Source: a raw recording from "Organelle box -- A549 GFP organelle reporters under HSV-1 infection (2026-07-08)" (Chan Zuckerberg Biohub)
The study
Live A549 human lung adenocarcinoma cells, each well carrying one GFP-tagged organelle marker, are left uninfected or given mCherry-tagged herpes simplex virus 1 (HSV-1) at MOI 3 and imaged by spinning-disk confocal every 3 h. For this marker there are 21 infected fields (wells B5, C5) and 14 uninfected fields (A5, D5).

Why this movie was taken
It is one field of a systematic collection following organelles during infection, not chosen for what it shows; it may be uneventful. This well received virus. Top left: GFP-tagged ATP1B3 (plasma membrane marker), a maximum projection that may not span the cells' whole depth. Top right: label-free phase, one plane. Bottom left: the virus's mCherry, which fills infected cells, one plane. Bottom right: Hoechst (DNA), one plane. 0.351 µm per pixel. Six frames, at 0, 3, 6, 9, 12 and 15 h after virus addition; one is black because no cells were in focus, and later frames were cut for that reason. Single planes can miss cells visible in the projection. Contrast is fixed, gamma 0.7; bright parts can saturate. Bleaching, drift and focus are uncorrected. Cells can move, divide or detach unseen between frames.

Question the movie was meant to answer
Do the ATP1B3 signal, cell shape, nuclei and viral mCherry change over the hours after virus is added, and if so, how and when?

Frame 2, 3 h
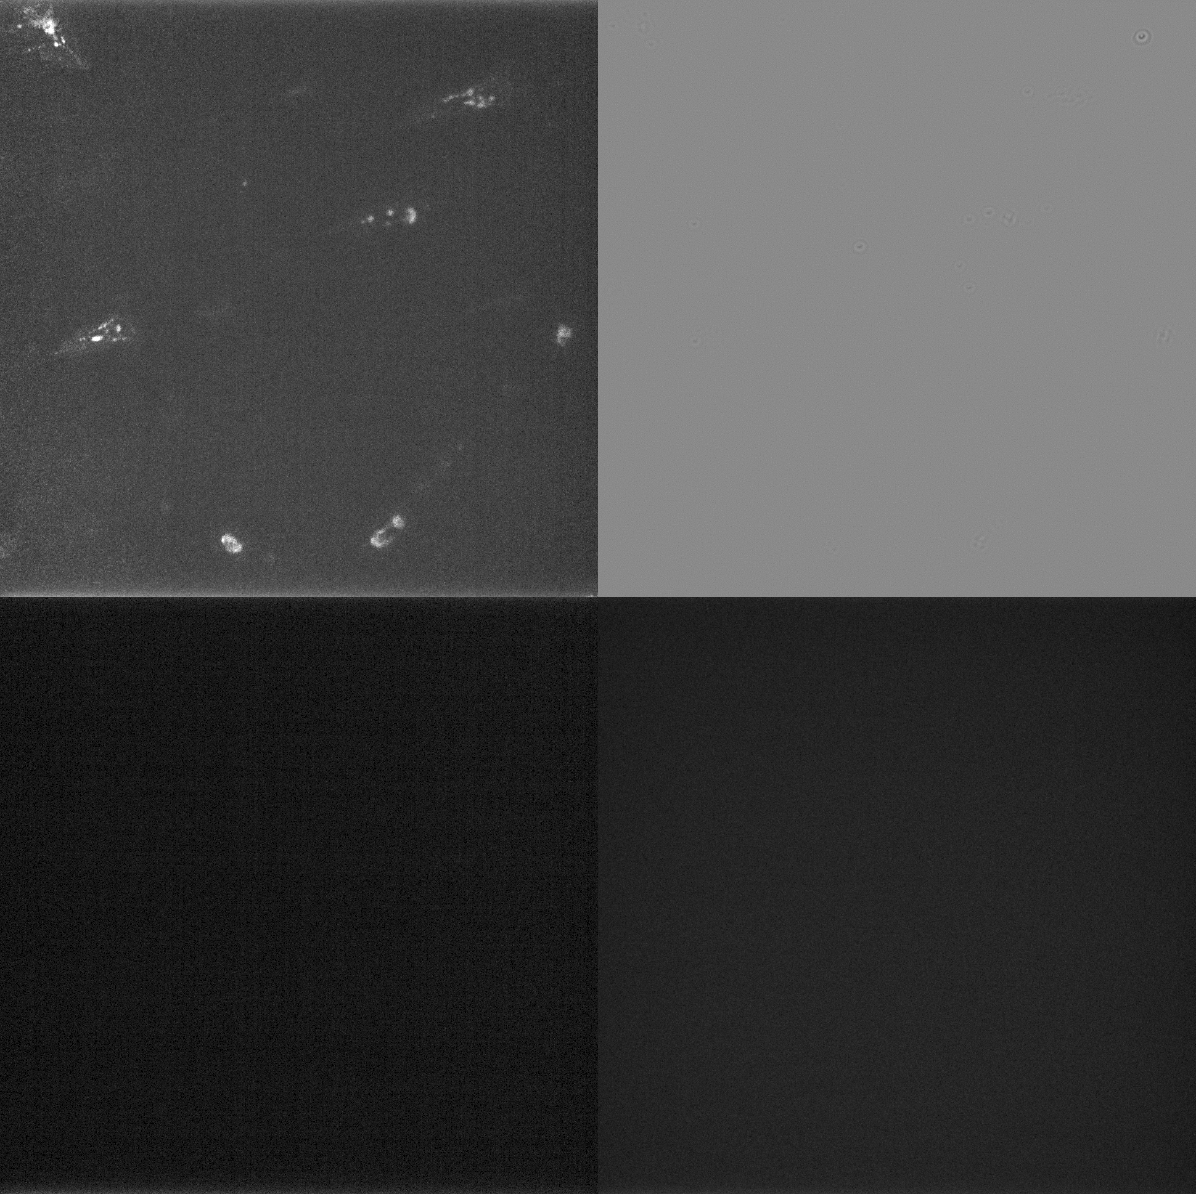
The cells are A549, a lung epithelial cancer line that grows attached and spread. Their tagged protein, ATP1B3, is the β3 subunit of the Na⁺/K⁺-ATPase, which exports sodium and imports potassium. β subunits help fold the catalytic α subunit in the ER and escort it to the surface, so the marker normally outlines the plasma membrane, with some in secretory and endocytic compartments. HSV-1 fuses with cell membranes, delivers its genome to the nucleus, and later remodels host membranes for assembly and exit. At MOI 3, about 95% of cells should receive an infectious particle if delivery is even. The experiment asks whether infection redistributes ATP1B3 as mCherry accumulates.

At 3 h, a few scattered structures carry ATP1B3 mostly in bright puncta, set in faint, tapering bodies, rather than along continuous outlines. In living cells such puncta would be endosomes, lysosomes or Golgi-derived carriers. Here phase shows small refractile specks at many of the same puncta but no cell body around them, so its plane is near these structures and intact cells should have been visible. Membrane left behind by cells is therefore possible, and the smaller compact, partly ring-like bodies could be blebs, large vesicles or fragments of rounded cells.

Hoechst shows no nuclei, although its plane could lie elsewhere. The absent mCherry cannot show that anything here is uninfected, since 3 h is also early for strong viral reporter expression. Without an earlier frame, the puncta cannot be attributed to virus.

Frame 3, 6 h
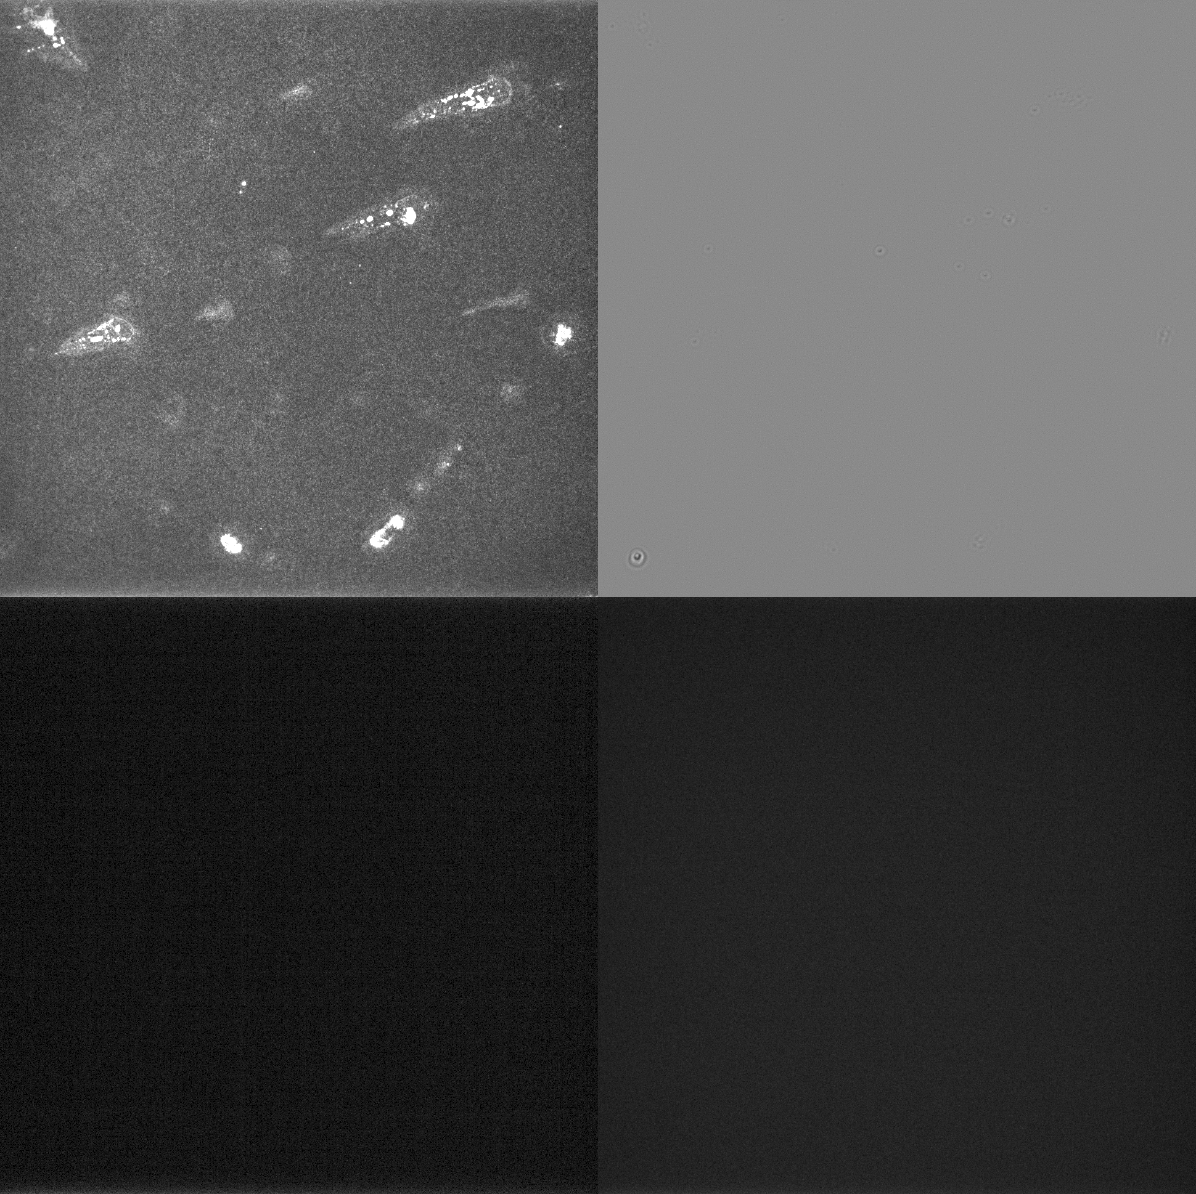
The ATP1B3-bearing structures are probably membrane remnants stuck to the substrate, not working cells. Over three hours none moves on its own, and the large puncta within the tapered bodies keep the same arrangement. Endosomes and secretory carriers in living cells normally shift within minutes, and A549 cells usually creep or change shape over hours. Phase again shows specks at many puncta but no surrounding cell bodies, and Hoechst still shows no nuclei. Two loose refractile particles, one beside a tapered body, sit 6–7 µm from where they lay at 3 h, more like settling or drifting fragments than cell movement. Detached or dying cells could leave such footprints, though very flat, arrested cells remain possible.

ATP1B3 appears brighter, revealing thin outlines, small puncta and fainter patches. These faint features gain three- to fourfold in contrast along one side of the field and mostly five- to tenfold elsewhere, while the background does not quite double. Large and tiny structures gain together, with finer detail. A change in focus or projection depth explains this better than new synthesis, which nuclei-free patches could not support. mCherry is still absent, which says little about infection here, since remnants without nuclei could not express viral genes.

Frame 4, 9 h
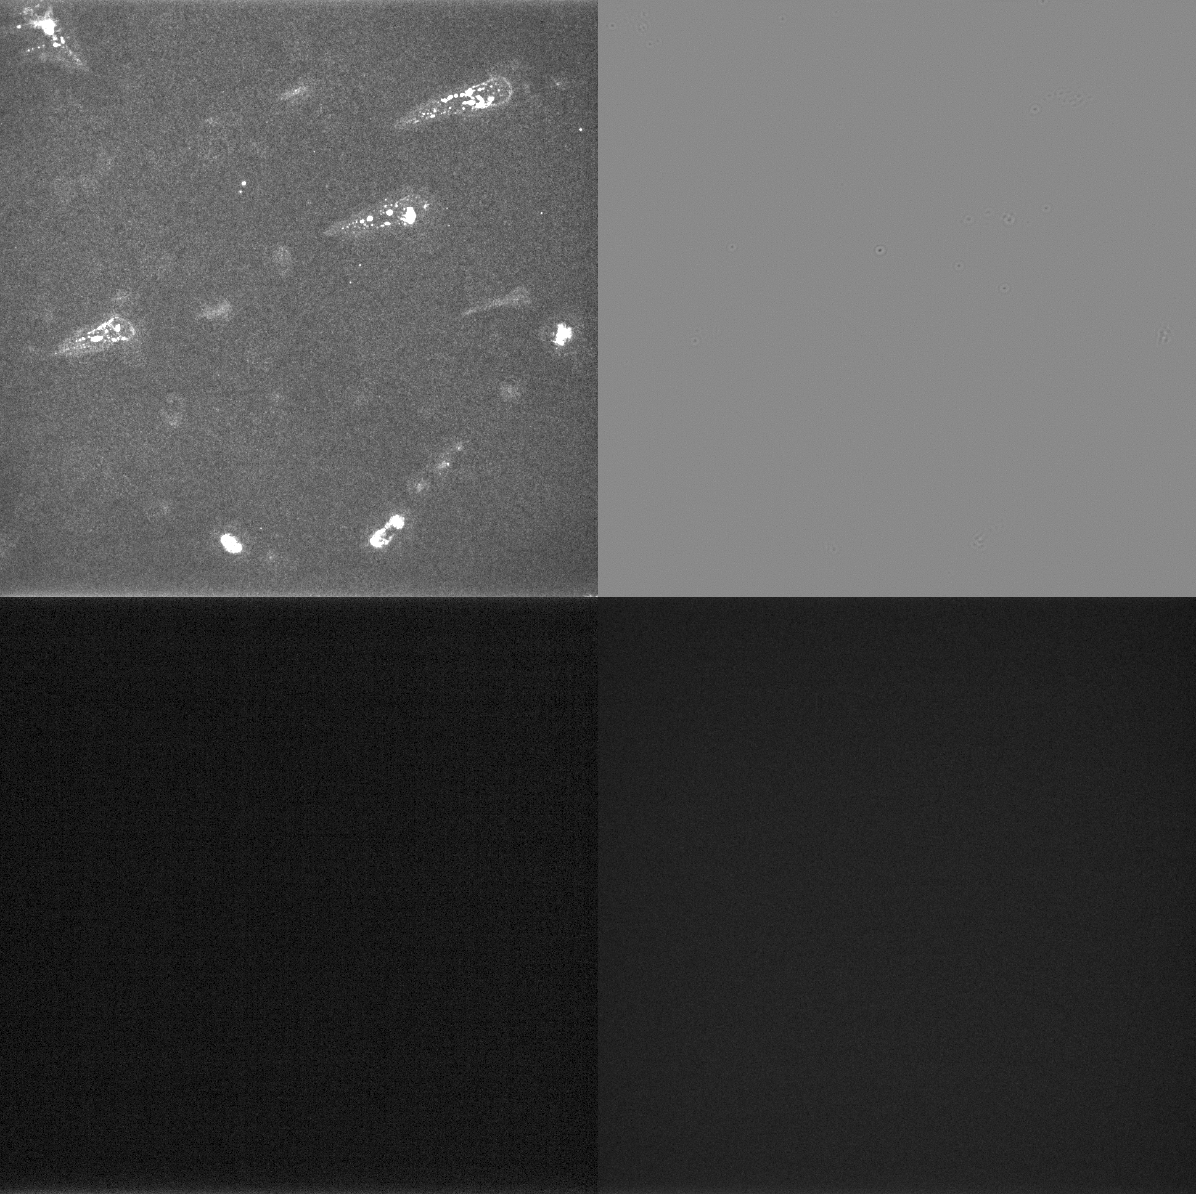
The ATP1B3-bearing structures stay inert, which strengthens the case for stuck membrane remnants. The tapered bodies keep their outlines and large puncta in the same arrangement, as they have since 3 h. The compact bodies neither spread nor break up, and the row of faint patches leading to one of them stays put, perhaps membrane left along a track or retraction fibre. Living cells would be expected to recycle or degrade some of this protein and move its vesicles. Without working trafficking or lysosomes, the GFP can simply persist, as GFP is a stable protein.

Faint patches change only slightly and not together, some gaining a little contrast and several clearer ones losing a little, while the background rises. A small focus or background change explains this better than new or lost membrane.

In other studies at this dose, many cells have reached late HSV-1 gene expression by about 9 h, and in another field of this well cells begin to fill with mCherry at 9 h. Its absence here, with still no Hoechst-stained nuclei, probably reflects a lack of cells able to express it in view, not failed virus delivery or resistance to infection.

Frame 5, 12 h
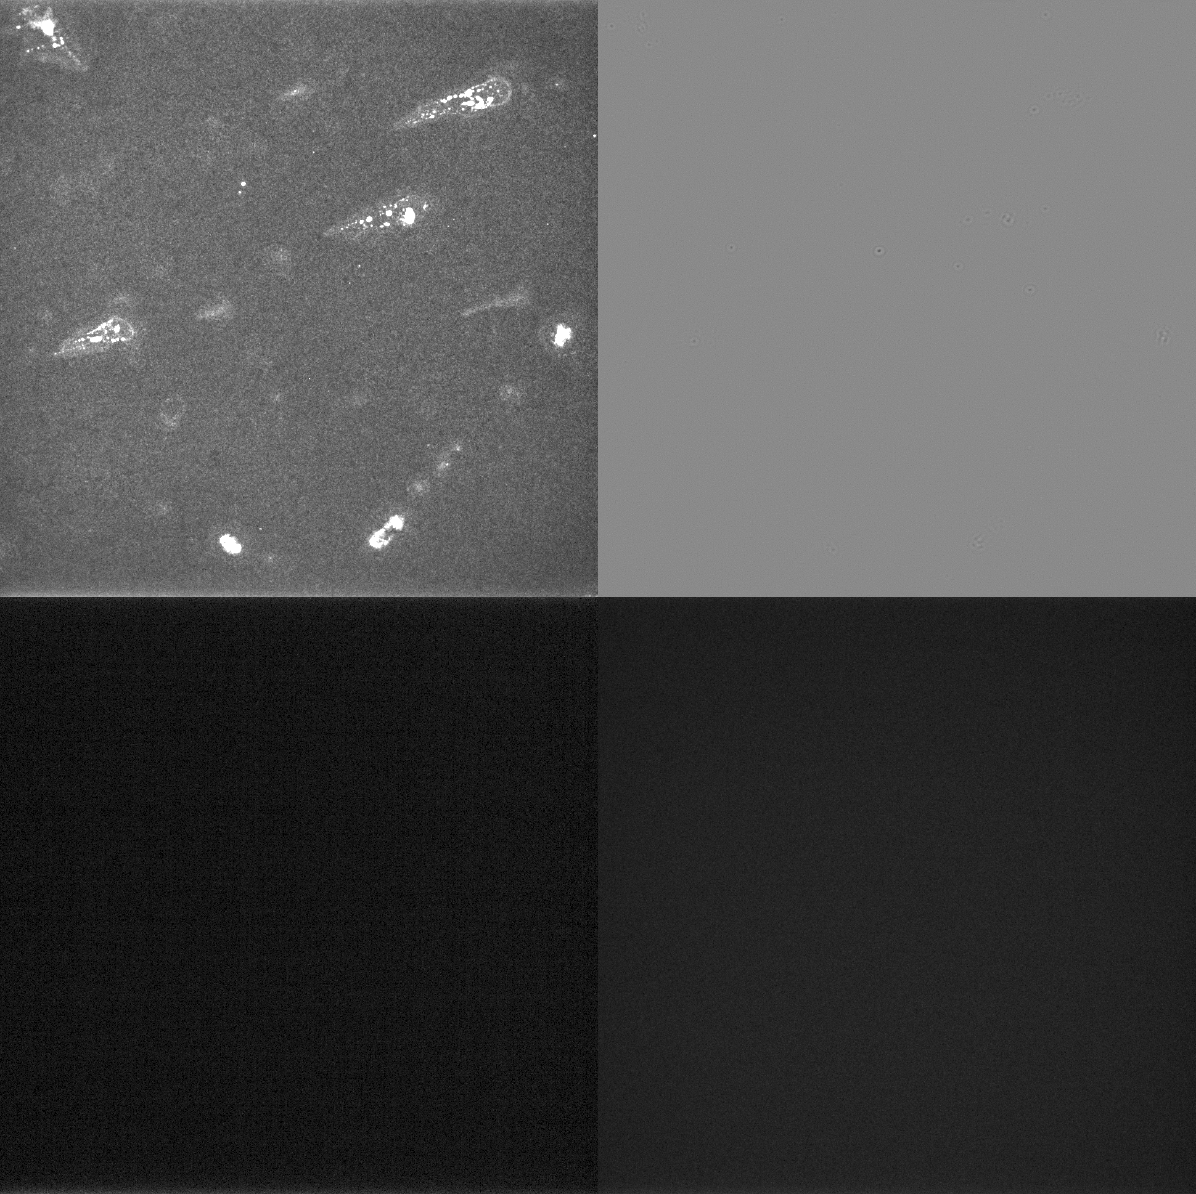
The membrane remnants stay inert for another three hours, so the system did not visibly change. The tapered bodies keep their outlines and the same pattern of large ATP1B3 puncta, and the compact bodies and the row of patches beside one of them hold their places. Nine hours without trafficking, spreading or retraction is hard to reconcile with living A549 cells. Only a few isolated ATP1B3 specks appear, vanish or shift, probably loose membrane fragments or vesicles in the medium.

The persistent GFP suggests that the tagged protein is neither being visibly cleared nor replaced, though saturation could hide modest loss in the brightest bodies.

In other studies, 12 h is late in a high-dose HSV-1 cycle, when infected cells often round up. Here there is still no mCherry and no Hoechst-stained nucleus. Those single planes could miss cells, but the fixed ATP1B3 shapes independently argue against living cells here. The field therefore gives no evidence for or against viral remodelling of ATP1B3.

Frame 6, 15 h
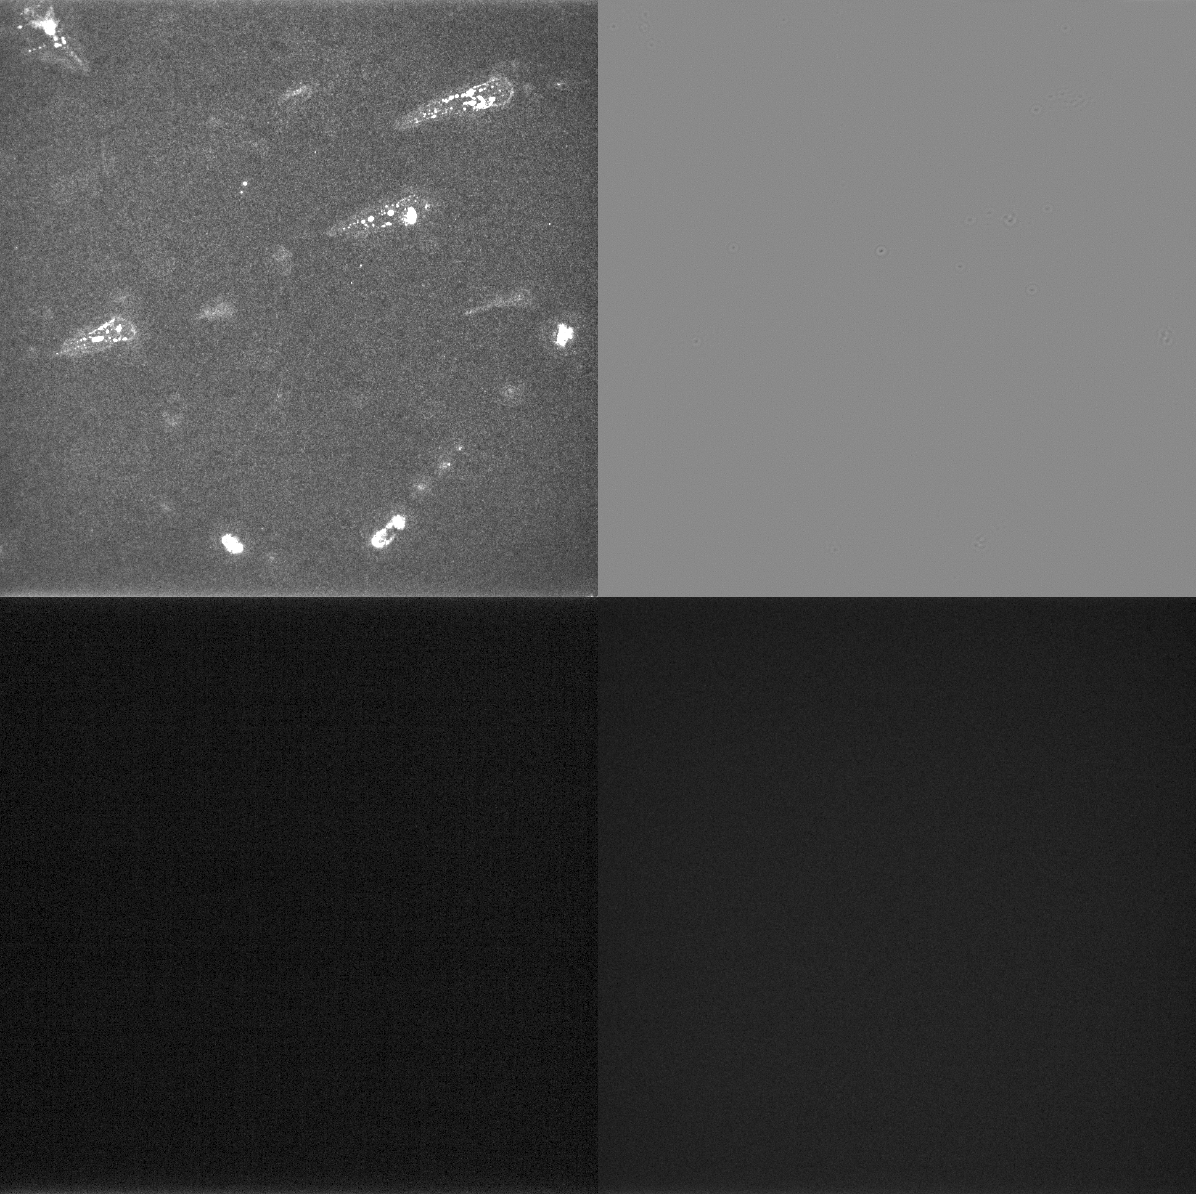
The membrane remnants remain inert to the end of the series, so the system did not visibly change. The tapered bodies keep the same ATP1B3 puncta and outlines, and they shift with the compact bodies by the same 0.6 µm, which is stage drift rather than migration. The faint ring-like patch is less complete, close to the noise. A focus change could explain this, although slow loss of loosely attached membrane is possible.

The remnants were already in place by 3 h, earlier than HSV-1 usually destroys cells in other studies, and cells in other infected fields of this experiment are still attached well beyond that. They were therefore probably left by cells that detached or died for other reasons, such as handling or poor attachment, but the black 0 h frame leaves this untested.

With still no mCherry or Hoechst-stained nuclei, the field shows no detectable infection response. It cannot tell us whether HSV-1 redistributes ATP1B3, because no demonstrably living cell was followed.

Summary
ATP1B3, the Na⁺/K⁺-ATPase β3 subunit, normally reaches the surface through the ER and Golgi and is recycled or degraded through endosomes and lysosomes. HSV-1 needs a working host nucleus and secretory pathway to make its proteins and envelope new particles, so infection could disturb this traffic. This field shows no demonstrably living cell in which that could happen. From 3 h, ATP1B3 marks a few tapered bodies with large puncta, smaller compact bodies and fainter patches. They are probably membrane left on the substrate by cells that detached or died, though very flat, arrested cells are not fully excluded. ATP1B3 appears brighter at 6 h, revealing outlines and patches. Faint features gain roughly three- to tenfold in contrast, unevenly across the field, while the background does not quite double, so a focus or projection change is likelier than new synthesis. From 6 to 15 h the bodies keep their shapes and main puncta, without spreading, retracting or dividing; apart from shared stage drift, they stay within about 0.1 µm. Only isolated specks and loose refractile particles come, go or shift. Nuclei and mCherry never appear.

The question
This movie does not answer it. The tapered and compact ATP1B3 bodies keep their shapes and main puncta from 6 to 15 h; the only clear change in ATP1B3, brightening between 3 and 6 h, cannot be assigned to infection. Phase shows specks at many of the puncta but no recognisable cell bodies, so intact cells were probably not at that level. Hoechst shows no nuclei and mCherry stays at background in all five usable frames. Those single planes may have missed cells, so the absent signals do not prove that cells were absent, uninfected or resistant. The black 0 h frame removes the baseline. Fields with visible nuclei are needed. In two infected fields, one from this well, mCherry filled cells from 9 h and ATP1B3 signal fell as cells rounded or narrowed, while in two uninfected fields ATP1B3 held or rose without mCherry. The virus and reporter therefore worked in this well, and this field's silence is local.

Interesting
First, several tapered bodies and one faint streak lie nearly parallel, within a few degrees, with narrow ends pointing the same way, although the body at the field's corner points differently. Fluid shear during washing or a shared migration direction before 3 h could have aligned them. I am confident of the alignment but not its cause. Filming through medium exchange at different flow directions would test it.

Second, large puncta persist inside the tapered bodies, and many are refractile in phase. They could be sealed vesicles, collapsed membrane or arrested endosomes. I am fairly sure they hold their places, but unsure what they are. Photobleaching recovery, LAMP1 or EEA1 staining and electron microscopy would help separate these.

Third, the row of patches beside one compact body could be remnants of a retraction fibre or migration track, possibly including migrasomes, which form as swellings on retraction fibres (PMC9950420). This is a guess, as its formation was not seen. Frequent imaging before virus addition, with a tetraspanin-4 marker, would test it.

